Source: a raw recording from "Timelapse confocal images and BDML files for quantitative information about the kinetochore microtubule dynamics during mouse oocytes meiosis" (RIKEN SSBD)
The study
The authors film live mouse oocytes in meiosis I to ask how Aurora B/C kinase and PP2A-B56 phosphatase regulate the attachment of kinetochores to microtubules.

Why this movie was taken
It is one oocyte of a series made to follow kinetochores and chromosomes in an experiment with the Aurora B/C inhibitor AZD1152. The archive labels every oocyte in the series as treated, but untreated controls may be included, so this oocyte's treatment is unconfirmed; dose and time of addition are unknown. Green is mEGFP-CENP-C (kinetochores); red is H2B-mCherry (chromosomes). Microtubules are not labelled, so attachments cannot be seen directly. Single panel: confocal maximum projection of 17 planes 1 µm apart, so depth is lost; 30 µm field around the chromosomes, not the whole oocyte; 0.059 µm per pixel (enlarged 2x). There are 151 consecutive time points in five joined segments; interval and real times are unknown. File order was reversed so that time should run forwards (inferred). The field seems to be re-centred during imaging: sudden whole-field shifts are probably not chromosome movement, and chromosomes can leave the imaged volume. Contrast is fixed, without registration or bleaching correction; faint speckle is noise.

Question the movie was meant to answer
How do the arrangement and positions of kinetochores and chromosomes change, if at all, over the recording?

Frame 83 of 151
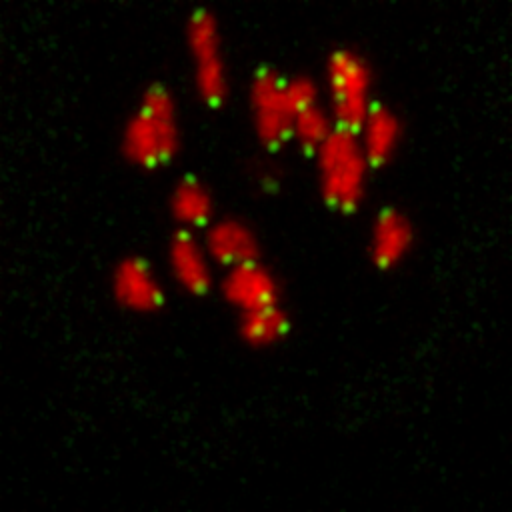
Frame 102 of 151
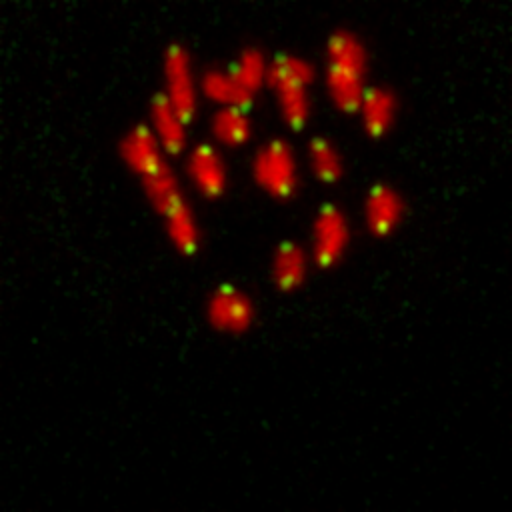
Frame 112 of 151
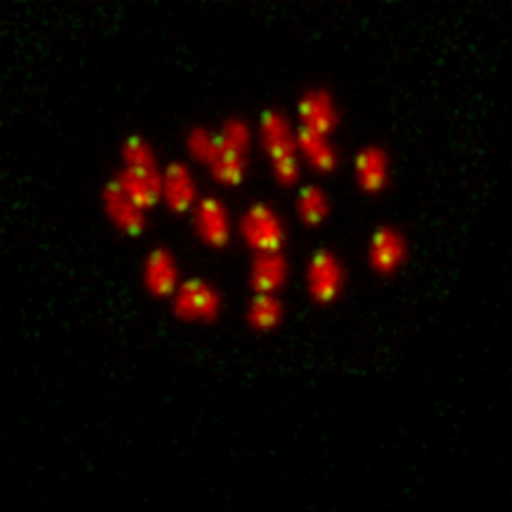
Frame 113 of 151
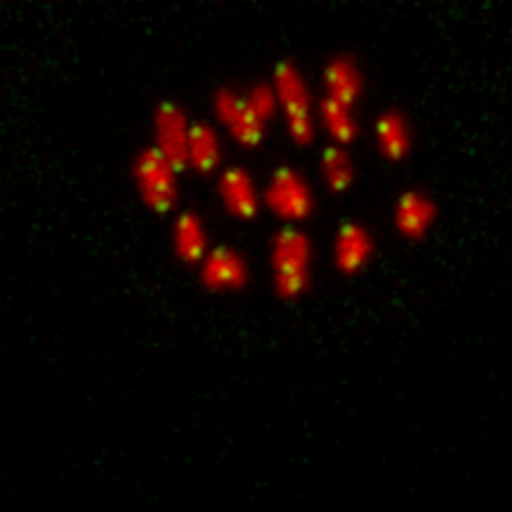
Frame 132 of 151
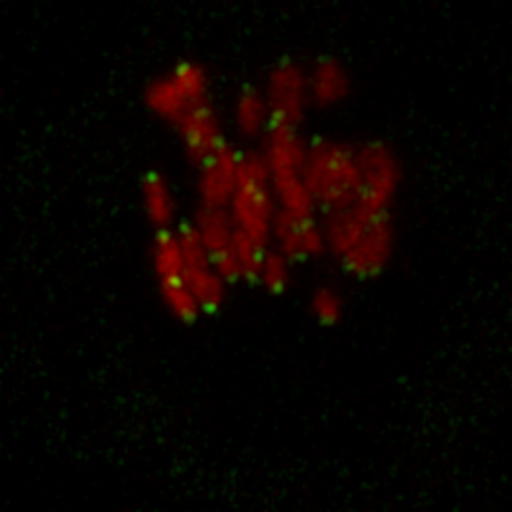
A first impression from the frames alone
One bivalent keeps its kinetochores together on one side for a long time and may enter anaphase poorly oriented. Seen: from frame 86 to about 116 this body has its two CENP-C foci only about 1 to 1.4 µm apart and facing the rest of the set, while most isolated pairs lie on a shared axis 2 to 3 µm apart. Near end-on (frames 121 to 125) a V-shaped body with both foci near its apex sits at the same edge; I infer it is the same bivalent. At frame 129 it lies off the main band, four frames before separated sets are seen. Established: mouse bivalents normally biorient after repeated correction that needs Aurora B/C. Inference: it may be mono-oriented or laterally attached, congressing without biorienting, and a candidate for one of the frame 134 laggards. Tilt and uncertain identity limit this.

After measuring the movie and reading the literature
A late chromosome pair aligns well before division
In one dividing mouse egg cell, a chromosome pair at the edge of the group held its two attachment points close together and crosswise, then turned into line with the others, stayed shorter than most of them for a while, and looked ordinary in the last four measured frames before the chromosomes separated.

The tests that would settle this could not be run: microtubules are unlabelled, only projections exist, and this bivalent's homologues could not be followed through anaphase. All below concerns one bivalent in one oocyte.

Bivalents must place their two kinetochore groups toward opposite poles before anaphase I. The first reader noticed a bivalent at the lower edge with close, one-sided CENP-C foci and proposed that it reached anaphase without biorienting.

The early state is seen. In 14 of 14 measured frames 78-97 the pair lies 49-87 degrees from the axis shared by isolated comparators. Its spacing is 1.49 um in 78-85 (ratio 0.50) and 0.78 um in 91-98 (0.28), with arms pointing outward. Frames 86-90 merge and identity there was judged by eye.

The state does not last. The pair turns unevenly in 98-103, and in 23 of 23 informative frames of 104-118 and 123-130 lies within 20 degrees of the common axis. From 112 every pair shortens, consistent with axis tilt, which makes a narrow appearance uninformative. The V-shaped body seen end-on is the same bivalent. In 127-130 its spacing grows 1.51, 1.94, 2.39, 3.21 um, ratio 0.95. This is four frames with few comparators, and at 127 it is still the shortest.

One result goes against calling it wholly ordinary. In 15 of 15 frames 104-118 it is the shortest or second-shortest isolated pair, ratio about 0.70, robust to thresholds. I first attributed this to rim position, but it is equally short against rim (0.66) and inner (0.68) pairs in 104-111. A private tilt or a small chromosome could produce it.

Projection could therefore create the later shortness. It cannot easily create the crosswise spell, because a private tilt of that size would itself be misorientation.

A persistent crosswise pair was found in 0 of 3 other movies (0 of 40 tracks, against 2 of 34 here), by a tracker with low sensitivity. Brief misalignment occurs in all of them.

The best explanation is late biorientation, about 80%; the cause and attachment type are untested. The nearest paper opened, PMC3898714, says many bivalents undergo error correction before stable biorientation. Nothing beyond this one bivalent's timing is new.

The upper-left body of frames 121-132 might be a better candidate for poor anaphase entry, but its offset is not distinctive: 5-10 of 46-49 detected foci per frame lie as far out in 127-131. Its link to a frame 134 laggard is untested.

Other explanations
1. Mono-oriented or laterally attached until anaphase (first reader): about 8%. For: crosswise in 78-97 and short in 104-118. Against: on axis 23/23; ratio 0.95 in 127-130. Axis and spacing do not exclude a wrong attachment.
2. A private tilt of this bivalent shortens it in projection: about 7%. For: depth is lost; comparators also shorten in 112-126. Against: its angle differs by 49-87 deg in 14/14 frames 78-97 while most comparators share one axis; such a tilt would itself be misorientation. It could explain the 0.70 ratio in 104-118.
3. Identity swap: about 5%. For: merging in 86-90. Against: no crossing seen in 91-129. A swap in 86-90 would detach only the early spell.
4. A small or compact chromosome with short stretch: not tested, and could act together with the best explanation.
5. Another bivalent is the poorly placed one: the V- or horseshoe-shaped body at the upper left, frames 121-132, 5-8 um from the median focus along an assumed axis; foci 0.6-1.4 um apart to frame 129, then 2.39, 2.73, 4.28 um (frame 125 unresolved). Against: the offset is not distinctive. In 127-131, 5-10 of 46-49 detected foci per frame also lie >5 um up, the target lies 4.2-4.9 um the other way, and plate tilt can produce both. Linking it to a frame 134 laggard is untested.

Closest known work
Nearest opened: PMC3898714 (passages): states that many bivalents undergo one or more rounds of error correction before stable biorientation, citing Kitajima 2011, and that the checkpoint response to a few misaligned chromosomes is weak. Same: a bivalent that is misoriented and later bioriented. Differs: it tests cohesin and the checkpoint.
PMC12457643 (opened in passages): mouse Kif11; prometaphase belt, outer-region pairs stretch later (citing Takenouchi 2024). Same: late stretching. Differs: population data and a Kif11 defect; our rim comparison does not show rim position as the cause.
PMC3816256 (opened in passages): Sgol2; lateral-to-end-on conversion and error-prone biorientation; Sgol2 loss delays biorientation.
Kitajima et al. 2011, Cell (not opened; cited in the three above): likely direct precedent.
PMC3220673 (not opened; abstract opening only): whether one bivalent can sustain the checkpoint.
Left as new: only the timing of one bivalent in this oocyte.

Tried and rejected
Automatic linking by phase correlation failed from frame 96 onward and before frame 85; discarded, and the pair was hand-chosen. The lowest red component alone jumps to neighbours from frame 106; not used for identity. Absolute spacing was rejected in 112-126 because all pairs shorten; same-frame ratios used. Angles in 120-122 are uninformative (end-on: 43, 62, 10 deg). The rim explanation was tested and not supported. The off-plate body was tested and its offset is not distinctive. Misaligned fractions in a check include the target itself, so they do not count other bivalents only. Frame 134 laggards could not be linked to any earlier body.

